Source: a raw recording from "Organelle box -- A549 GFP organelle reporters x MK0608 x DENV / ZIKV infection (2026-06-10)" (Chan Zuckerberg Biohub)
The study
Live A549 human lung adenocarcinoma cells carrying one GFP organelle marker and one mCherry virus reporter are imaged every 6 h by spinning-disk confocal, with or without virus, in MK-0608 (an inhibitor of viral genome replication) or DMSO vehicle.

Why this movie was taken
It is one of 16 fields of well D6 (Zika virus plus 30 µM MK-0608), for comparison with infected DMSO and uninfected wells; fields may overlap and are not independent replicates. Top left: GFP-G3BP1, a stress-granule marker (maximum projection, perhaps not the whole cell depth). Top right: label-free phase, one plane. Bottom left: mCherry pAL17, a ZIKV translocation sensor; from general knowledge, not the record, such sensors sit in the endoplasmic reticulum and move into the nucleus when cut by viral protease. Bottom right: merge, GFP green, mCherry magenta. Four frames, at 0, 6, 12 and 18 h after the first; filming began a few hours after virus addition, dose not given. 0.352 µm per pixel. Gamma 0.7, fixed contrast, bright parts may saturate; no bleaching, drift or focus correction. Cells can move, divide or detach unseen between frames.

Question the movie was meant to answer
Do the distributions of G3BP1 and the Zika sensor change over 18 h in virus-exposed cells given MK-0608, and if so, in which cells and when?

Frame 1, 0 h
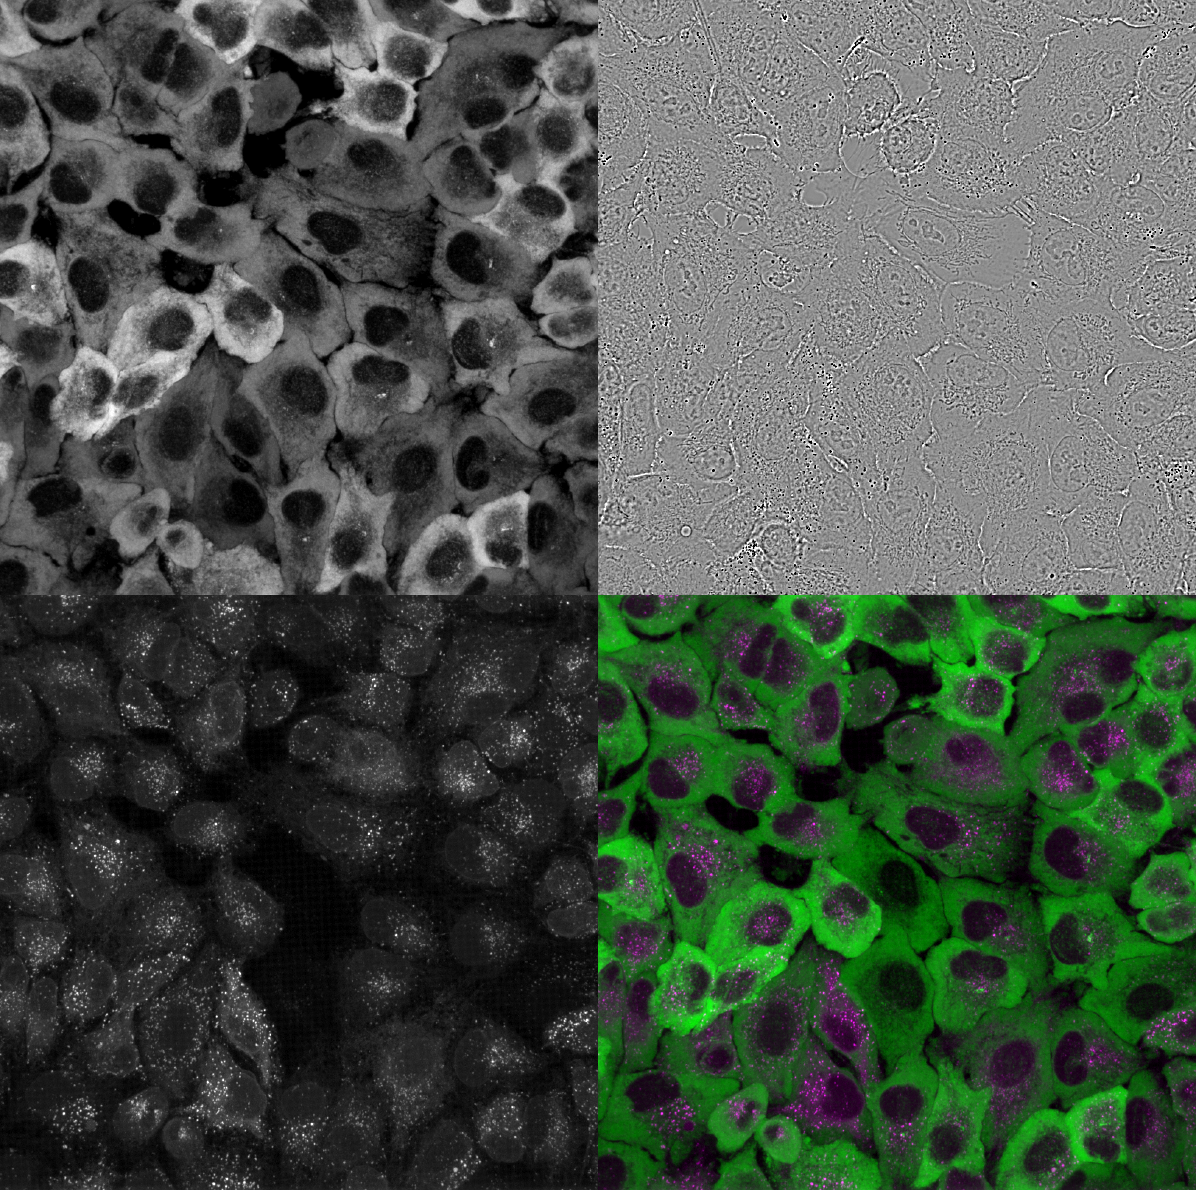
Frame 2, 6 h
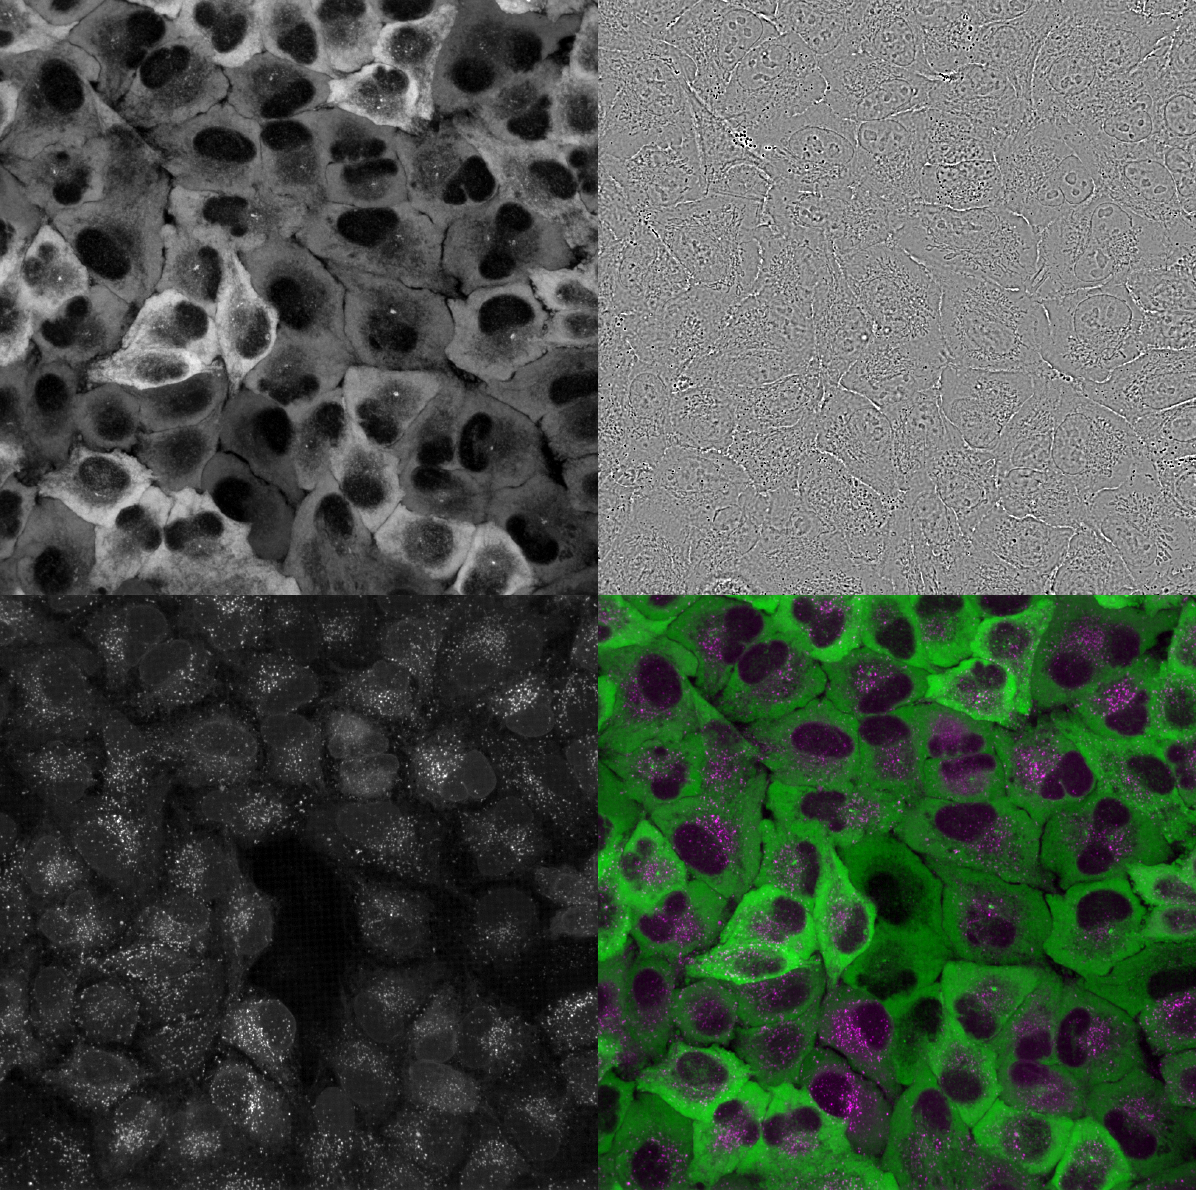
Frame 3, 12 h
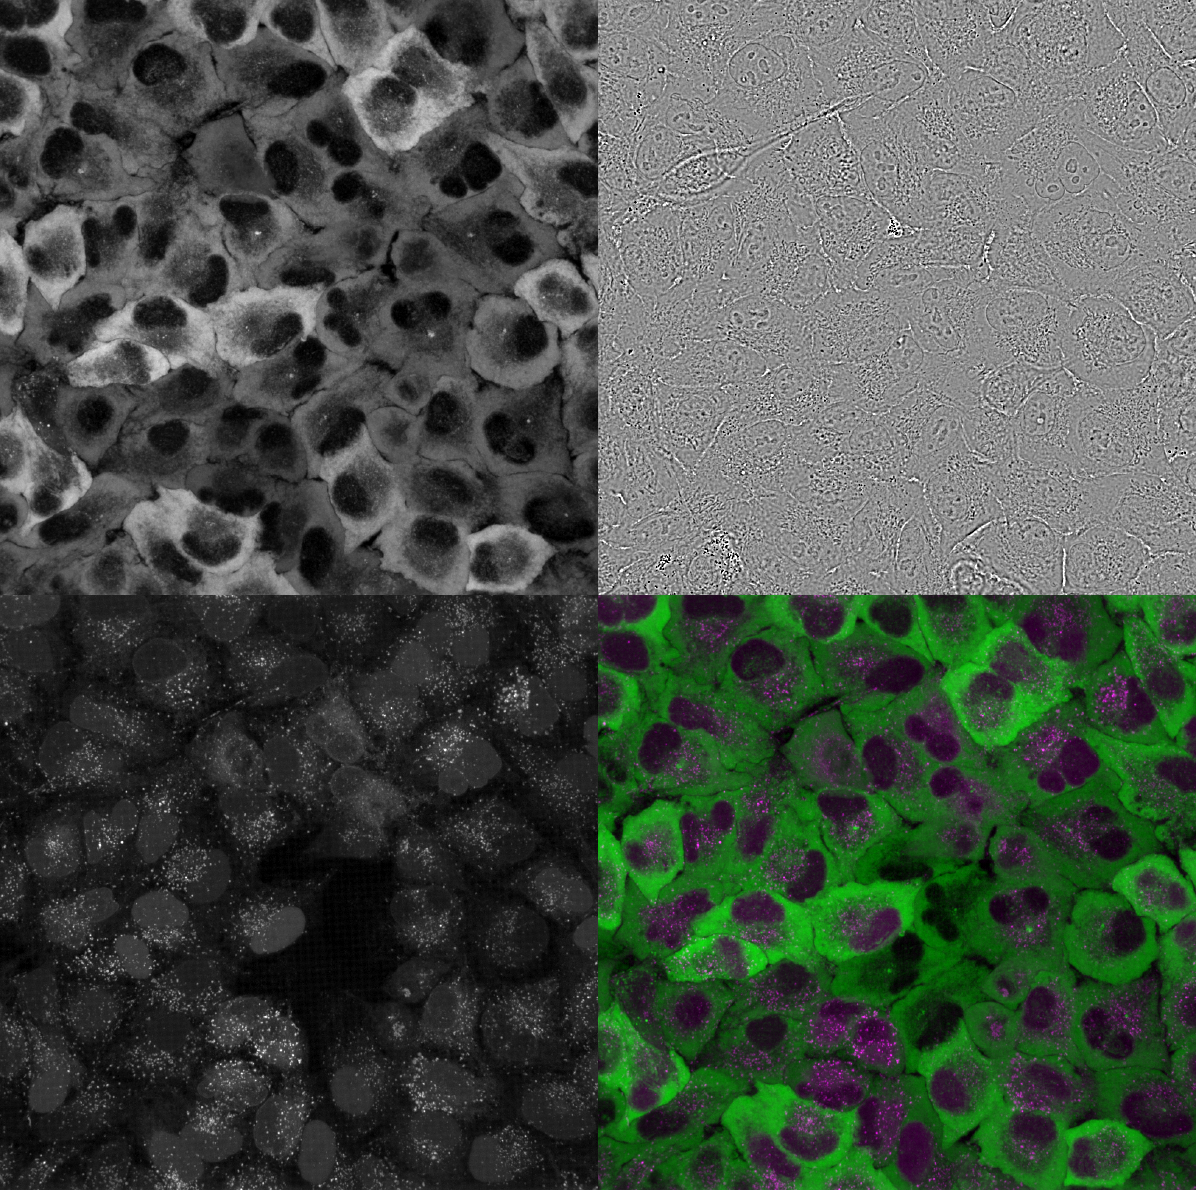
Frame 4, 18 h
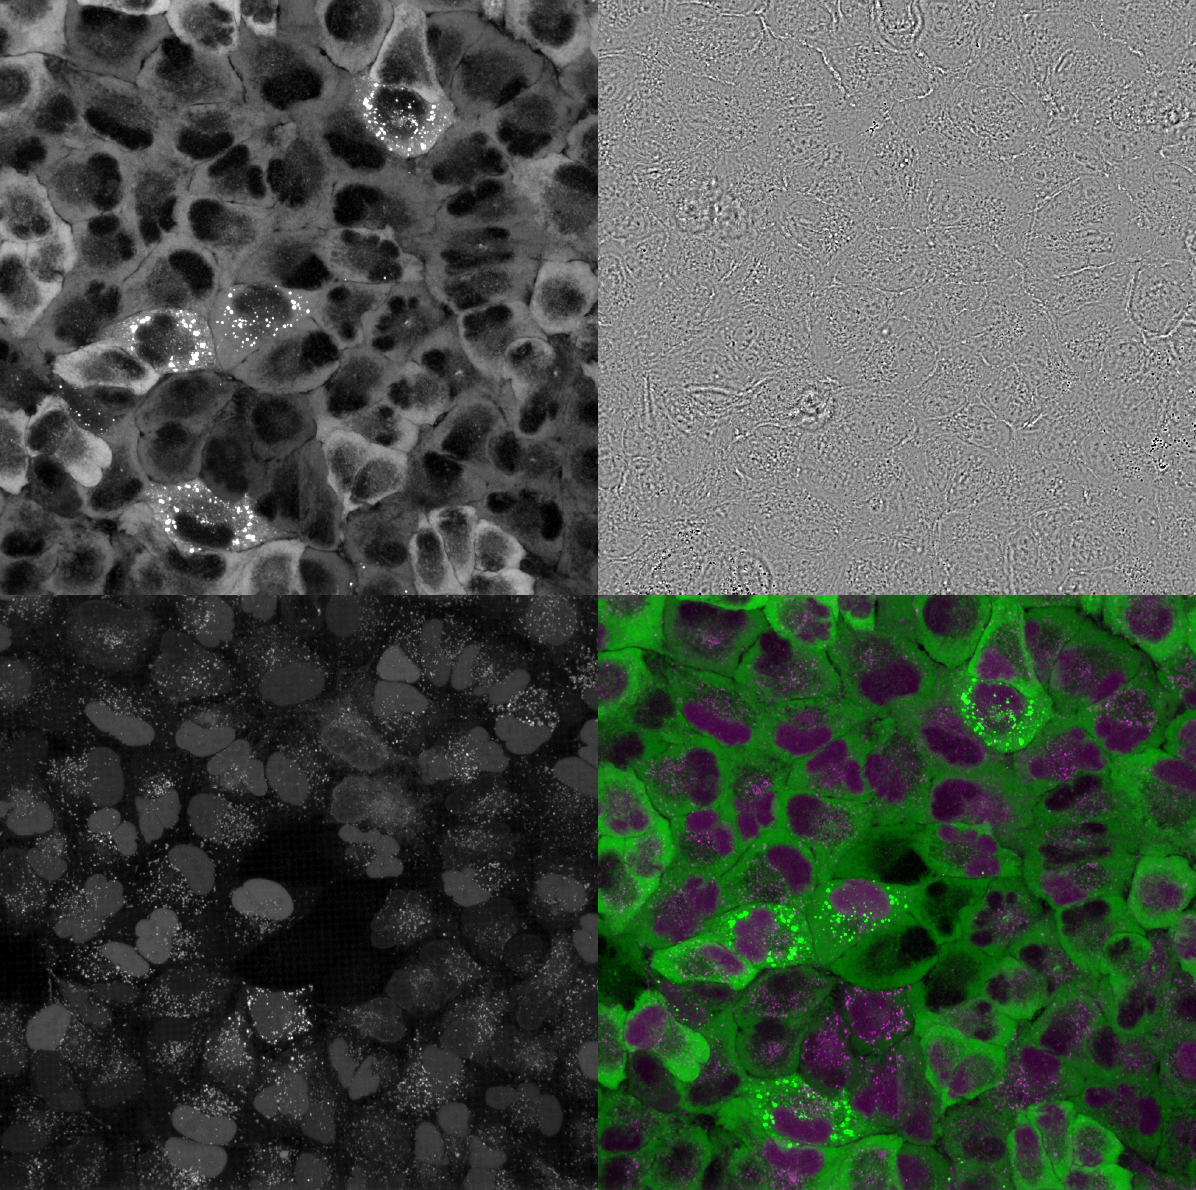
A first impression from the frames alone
Sensor enters nuclei despite MK-0608, apparently delayed rather than blocked. In the frames, mCherry lies beside nuclei through 6 h, fills some by 12 h and about half of the measured nuclei by 18 h, while the cytoplasmic haze falls. My notes record that uninfected fields with or without drug do not show this, and infected DMSO fields show it about one interval earlier. The sensor is known to need viral protease for release. I infer that protease builds up slowly, either from translated input genomes or from replication that escapes the drug. These sources predict different behaviour: input-only protease should plateau early, whereas the count still rises between 12 and 18 h, which favours some escape.

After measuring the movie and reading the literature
Zika protease sensor fires late despite replication drug
In two fields of one well of Zika-exposed human lung cells given 30 µM of a drug that blocks copying of the viral genome, a red viral-protease sensor still filled 26 and 39 nuclei by 18 h, about one 6 h frame later than in one well without the drug, while two uninfected fields had none.

The cause of the delay is untested: viral RNA, replicate wells, drug dose, an uncuttable sensor and a replication-dead virus are all missing.

Zika's protease works on the endoplasmic reticulum. The sensor is understood to be tethered there and to enter the nucleus once cut (general knowledge in the record; shown for a related reporter). Does it fire when genome copying is inhibited?

It does, late. Filled nuclei at 0, 6, 12 and 18 h number 0, 0, 7, 26 in the main field and 4, 4, 14, 39 in a second field of that well. Two DMSO fields of one well give 5, 15, 32, 34 and 3, 7, 32, 39. Two uninfected fields never exceed 5 and have 0 at 18 h. Drug is below DMSO at 12 h at all cut-offs; at 18 h they overlap. Haze falls 27% and 34% in drug, 52% and 66% in DMSO, and rises 4% and 18% in uninfected fields. Bleaching, focus, contrast or projection would not do this only in infected wells. Filling starts at 12 h here, not 6 h, and the 12 h rise is small: a looser detector could not separate it from the drug-only field, and one poor nuclear mask showed no drug effect at 18 h. The lag is about one frame by counts and up to two by haze. DMSO fields also looked slightly ahead at 0 h, so part of the delay may be a well difference.

The likeliest cause is ordinary: incomplete inhibition. In Vero this compound has Zika EC50 values of 1.3-20 µM, and 22 µM lowered viral RNA by 1.7 log10, although 11 µM nearly blocked antigen there. G3BP1 granule clusters also reach 3 and 8 in the drug fields at 18 h, and stay at 0 in the drug-only field.

The first reader's argument for escape fails. The sensor stores its cut product, so a small constant protease supply would also fill nuclei one after another; a related reporter rose linearly in dengue infection. Protease from incoming genomes alone is less likely, not excluded.

Granules lag in drug: 21 of 65 filled nuclei have them at 18 h, against 42 of 64 in DMSO at 12 h. But DMSO at 6 h has 10 of 22, and 4 of 14 uninfected 'filled' nuclei pass the same rule, so simple trailing may suffice.

The nearest paper opened is PMC4862633; what is left as new is only this time-resolved sensor readout in A549. The use is a caution: by 18 h the count of filled nuclei would make this drug look almost inactive, while the 12 h frame shows its effect.

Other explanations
1. Protease translated only from incoming genomes, integrated by the sensor (about 17%). For: fewer granules per filled nucleus, dimmer nuclei at 18 h (0.118, 0.120 against 0.147, 0.184). Against: near-DMSO number of filled nuclei by 18 h, some granules. Not excluded.
2. Replication before the drug was added or activated (about 10%). Time of addition is not in the record. Against: in Vero, addition up to about 10 h after infection still worked (at 178 µM).
3. The delay (not the filling) comes from a well difference in virus dose, density or start, not drug (about 10%). For: one well per arm; DMSO fields have more bright nuclear pixels at 0 h. Density: bare area at 0 h overlaps between wells (0.037 and 0.166 in D6; 0.072 and 0.029 in C6), but D6 closes to 0.007 and 0.014 by 18 h while C6 stays at 0.066 and 0.035, so no clear difference at the start.
4. Entry without viral protease: stress, envelope damage, drug effect on the sensor (<3%). Against: absent in drug-only cells; filled nuclei still exclude G3BP1, though the detector required that. Uncuttable sensor not tested.
5. Optical, projection or display artefact (<1%).

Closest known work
Nearest: PMC4862633 (opened, passages): MK-0608 (7DMA) against Zika in Vero. Same: drug, virus, dose-dependent incomplete inhibition near 22 µM. Differs: bulk endpoint, no single-cell sensor, other cell type; antigen nearly blocked at 11 µM. Left as new: only the time-resolved sensor readout in A549 at 30 µM.
PMC9640912 (opened, passages): ER-anchored protease reporter entering nuclei of living dengue-infected U2OS cells from about 8 h, rising linearly; not released by catalytically dead protease. Same: sensor principle and accumulation. Differs: dengue; no polymerase inhibitor in the passages read.
PMC12336820 (opened, passages): sensor timing shifts by about 4 h with cleavage sequence. Differs: sequence varied, not drug.
PMC6613768, PMC7307175 (not opened, abstracts): Zika and stress granules; RNase L and antiviral granules.
PMC6300258 (not opened, abstract): Zika inhibitors differ between Vero and hepatocyte-like cells.

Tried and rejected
Nuclear masks from the G3BP1 hole included gaps and missed lobed nuclei; their 18 h medians went against a drug effect and are reported. A red detector with a loose rule marked puncta clusters in uninfected fields (up to 15 at ratio 2.2) and was replaced. My earlier statement that drug stays below DMSO at 18 h at all cut-offs was wrong: they overlap (D6_3 47 against 37 and 39 at 2.0). A low granule threshold picked up normal specks. The Fisher test on unmatched clusters is withdrawn: cells share a well and clusters were not matched to nuclei. A check returned nothing and was rerun as a check. The 'rising count means escape' test was rejected because the sensor integrates. Searches for replication-dead virus kinetics, a polymerase inhibitor with a translocation reporter, and the dengue/SARS-CoV-2 reporter paper found nothing on point.

